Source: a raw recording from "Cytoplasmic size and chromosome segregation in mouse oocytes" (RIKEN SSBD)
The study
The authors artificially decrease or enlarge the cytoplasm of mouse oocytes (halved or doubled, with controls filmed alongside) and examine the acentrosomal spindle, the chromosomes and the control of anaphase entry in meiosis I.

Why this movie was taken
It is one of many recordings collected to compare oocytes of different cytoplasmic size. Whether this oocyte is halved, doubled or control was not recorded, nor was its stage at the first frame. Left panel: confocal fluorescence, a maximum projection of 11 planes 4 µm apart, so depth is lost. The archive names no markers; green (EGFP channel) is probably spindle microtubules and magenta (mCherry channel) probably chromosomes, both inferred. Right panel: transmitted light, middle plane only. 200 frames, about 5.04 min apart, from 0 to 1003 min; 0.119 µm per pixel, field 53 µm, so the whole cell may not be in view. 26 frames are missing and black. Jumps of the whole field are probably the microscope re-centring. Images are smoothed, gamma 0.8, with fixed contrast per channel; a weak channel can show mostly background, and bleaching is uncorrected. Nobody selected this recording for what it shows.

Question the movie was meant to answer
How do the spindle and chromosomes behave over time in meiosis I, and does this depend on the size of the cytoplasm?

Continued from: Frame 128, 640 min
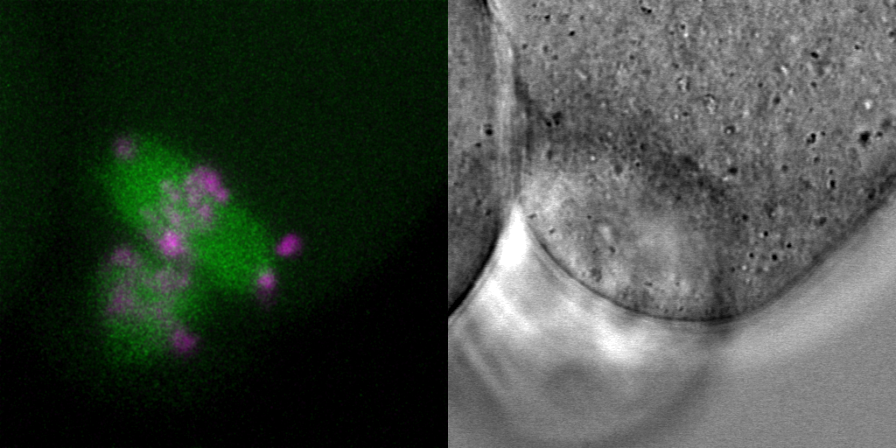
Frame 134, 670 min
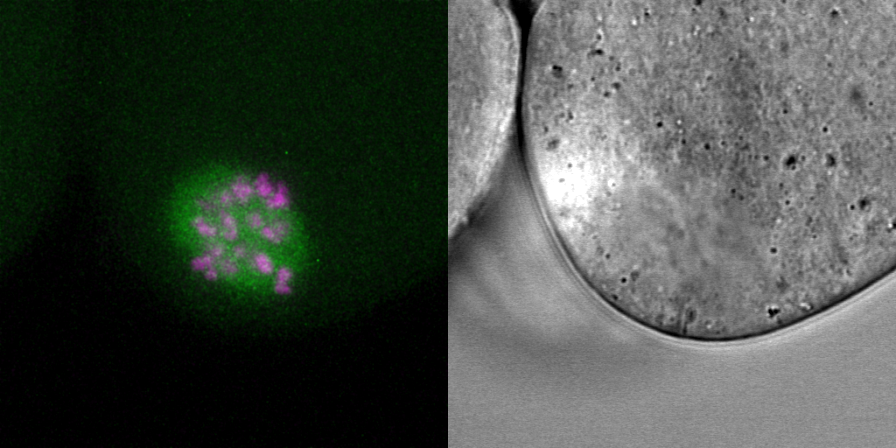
The oocyte is organizing its meiosis II spindle, and a three-dimensional turn probably now shows it obliquely. The probable microtubule marker shortens from a barrel about 24 µm long to a rounded mass about 18 × 13 µm by 660 min, while chromosomes spread into a disc-like patch of about 14 × 13 µm. Real shortening and inward congression may contribute. One straggler beyond an end of the barrel joins the group, but another still lies at the margin at 670 min, so a metaphase II plate is not established.

The polar body's chromosomes come to overlap the oocyte's spindle, dim at 645 min and are no longer separate by 650 min. The polar body itself does not disappear: from 655 min its blurred, rounded outline still projects beyond the oocyte's edge, beside the neighbouring cell, and brightens the part of the oocyte it overlaps. It has therefore rolled above or below the middle plane, and its chromosomes have probably left the imaged depth. Reabsorption is unlikely, and the 15–20 chromosome bodies that remain favour one retained set. From 660 to 670 min little changes.

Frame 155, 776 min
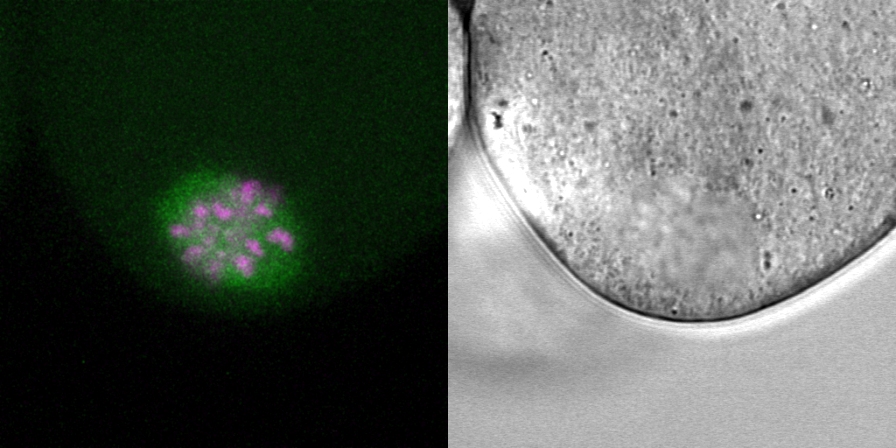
The oocyte has gathered its chromosomes into a probable metaphase II plate and is holding there. At 685 min the spindle tips far enough toward side view, about 20 µm long, for most chromosomes to form a band roughly 8 µm deep across its middle. One body lies several micrometres away toward one end. At 690 min, with the spindle still seen at much the same angle, that body is no longer separate and all visible chromosomes lie within a band about 10 µm deep, so it probably congressed within 5 min, though tilt could hide it.

At 726–741 min the spindle is seen nearly end-on. About 19–20 separate, well-spaced bodies fill a patch up to 16 µm wide, close to the 20 dyads expected in a euploid mouse egg. This strengthens the case for one retained set, although one extra or missing chromosome could go uncounted. The polar body stays in view only as a blurred lobe outside the oocyte's edge.

By 776 min the plate is oblique again, and no two sets have parted. This fits the usual metaphase II arrest, in which Emi2 restrains APC/C until fertilization. The spindle stays within a few micrometres of cortex, where actin normally anchors it.

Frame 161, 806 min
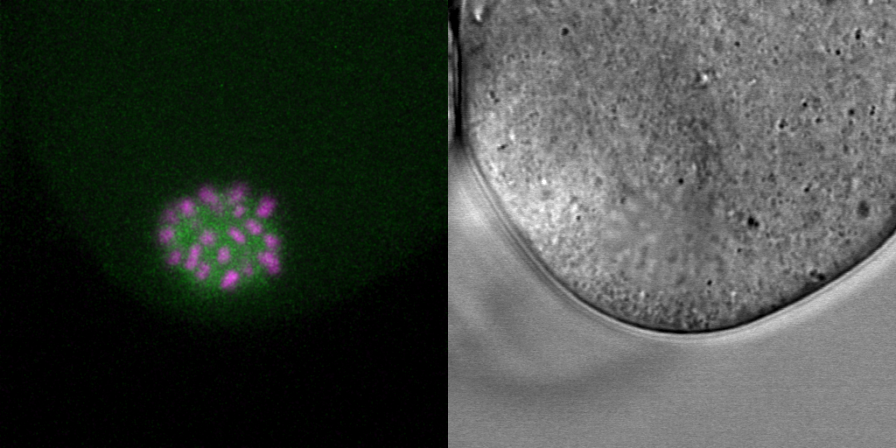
The oocyte is still holding in probable metaphase II, with its dyads intact and its spindle turned almost end-on. Between 776 and 786 min the probable microtubule marker, which had extended past the chromosomes on opposite sides, becomes mostly confined within and around them. The spindle tips slightly by 791 min, then faces us again through 806 min, so it wobbles rather than remodels.

About 20 compact bodies are spaced over a patch roughly 15 × 13 µm, larger ones often at its rim. This again fits one near-complete haploid set of dyads, although projection prevents an exact count. No smaller, more numerous bodies appear, as sister separation would produce, but an end-on view could hide two sets lying above one another.

The spindle keeps its place about 5 µm from the nearest visible cortex while surrounding granules change from frame to frame. Cytoplasmic flow, probably actin-driven, or slight refocusing could explain that; steady position fits cortical anchoring but does not prove it.

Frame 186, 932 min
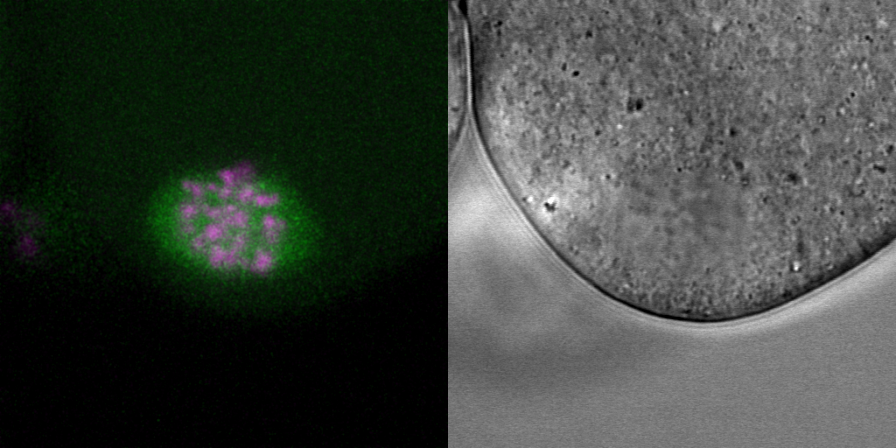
The oocyte keeps its probable metaphase II spindle throughout and late in the interval begins to turn it. Until about 907 min roughly 20 compact bodies remain evenly spaced in an end-on array, consistent with continued Emi2-dependent restraint of APC/C. From 912 min the probable microtubule marker extends beyond the chromosomes, and by 932 min it forms an oval about 21 × 14 µm, compared with about 17 × 14 µm before. The chromosomes draw into a slightly tighter patch, about 12 µm across, and overlap more.

Tilting toward side view explains this. Neither marker changes clearly in brightness, unlike anaphase I, when the microtubule signal nearly doubled and the chromosomes broke up into smaller, dimmer bodies. Only the length of the array grows, while its width stays constant. No two sets are visible, and nothing here points to early sister separation.

From about 867 min, separate chromosomes with diffuse microtubule signal appear outside the oocyte's edge, on the side of the neighbouring cell, where the polar body's blurred lobe lies. They probably belong to the polar body returning to the imaged depth, although they could be the neighbour's.

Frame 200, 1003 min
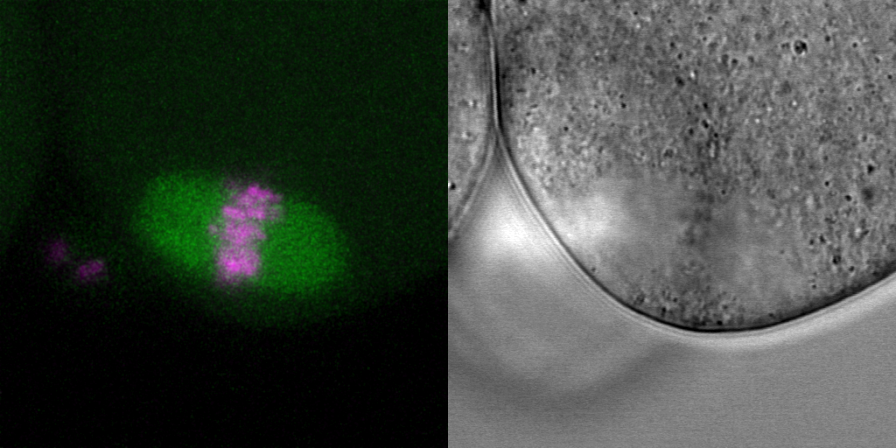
The oocyte ends the recording in metaphase II, its spindle having turned broadside so that the arrest can at last be read directly. From 943 to 978 min the chromosome patch narrows progressively as the probable microtubule marker lengthens from about 22 to 25 µm. By 1003 min one plate about 12 µm long and 6 µm deep crosses the middle of a broad-ended spindle about 26 µm long and 14 µm wide. No second set is visible, so sisters remain together. Continued Emi2-dependent restraint of APC/C fits, though it is not tested here.

The spindle occupies a granule-poor zone about 3 µm from the cortex and lies approximately along it, the usual parallel resting position. Either the spindle or the whole oocyte may have turned.

Outside the oocyte's edge, two small chromosome clumps persist beside the rounded, out-of-focus lobe, supporting the polar body interpretation. Their microtubule signal fades to near background by 973 min, through disassembly or altered depth. The oocyte's size class remains unknown.

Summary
A mouse oocyte segregates homologues without centrosomes, on a spindle built from organizing centres and chromosome-driven microtubules. This oocyte began with its germinal vesicle intact (0 min) and broke it down at 35–40 min, as expected when Cdk1 activity rises. The probable microtubule marker spread around the chromatin from about 55 min and filled a spindle-sized mass by 101 min. Bivalents remained scattered until about 200 min and formed a loose metaphase plate by 287 min, which then tightened and loosened repeatedly. The spindle kept a length of roughly 27 µm in side view, while its centre slowly moved from 16–17 to about 10 µm from the nearest cortex before anaphase.

Homologues began to part between 509 and 514 min, presumably through APC/C and separase, and the cortex bulged by 519 min. The sets reached about 30 µm apart by 554 min as the furrow squeezed the central spindle. The microtubule bridge to the polar body showed a gap by 615 min; membrane abscission was not resolved. Without re-forming a nucleus, the oocyte built a second spindle by 625 min, gathered a probable plate by 685–690 min and was clearly in metaphase II at 1003 min, consistent with Emi2-dependent arrest.

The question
The movie answers the question partly. It gives one oocyte's timetable: prolonged prometaphase (101–202 min), congression (222–287 min), a broad-ended spindle with a fluctuating plate (423 min), anaphase about 8 h after envelope breakdown (514 min), and elongation with furrowing (549 min). Three other recordings of the set, also of unrecorded size, entered anaphase about 6.7–8.4 h after breakdown, so this timing is unremarkable. A chromatin body trailed the oocyte's set at 524–539 min, drew steadily closer and merged by 544 min, so missegregation is unproven. Tilt and projection limit judgements of alignment.

It does not answer the size question. The whole oocyte is never in view and its size class is unrecorded. The visible cortex before anaphase curves like a cell about 60 µm across, but local flattening or an off-centre section could mislead, so this does not assign a class. Checkpoint activity and kinetochore attachment are also unlabelled.

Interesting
First, meiosis II alignment looked much faster: roughly 75 min from bridge loss to a probable plate, against about 250 min from envelope breakdown in meiosis I. Retained microtubules could explain this, and so could ready spindle factors: in mouse oocytes, meiosis II cytoplasm contains upregulated factors, including Prc1, that support kinetochore-independent spindle bipolarization (PMC7253481). I am moderately sure, given tilt. Depth-resolved tracking, with microtubules briefly depolymerized at the transition, would test it.

Second, the polar body's chromosomes spread over a rounded microtubule mass at 620–640 min, suggesting that its cytoplasm still supports M-phase assembly. Chromosomes on a microtubule array also appear in the polar bodies of the other three recordings, so this is not peculiar to this oocyte; its cause is a guess. A Cdk1 activity sensor and polar body ablation would help.

Third, the spindle entered anaphase lying along the cortex, a crease formed within about 10 min, the spindle then turned toward the bulge (529–549 min), and the polar body lobe reached about 30 µm across. Spindles not perpendicular to the cortex furrow earlier, and need migration into a protrusion after anaphase onset to divide very unequally (PMC6168559). Late turning might therefore enlarge polar bodies. I am unsure, because tilt, flattening or unusual oocyte size could contribute. Whole-cell volume imaging with labelled actin, across known oocyte sizes, would test it.

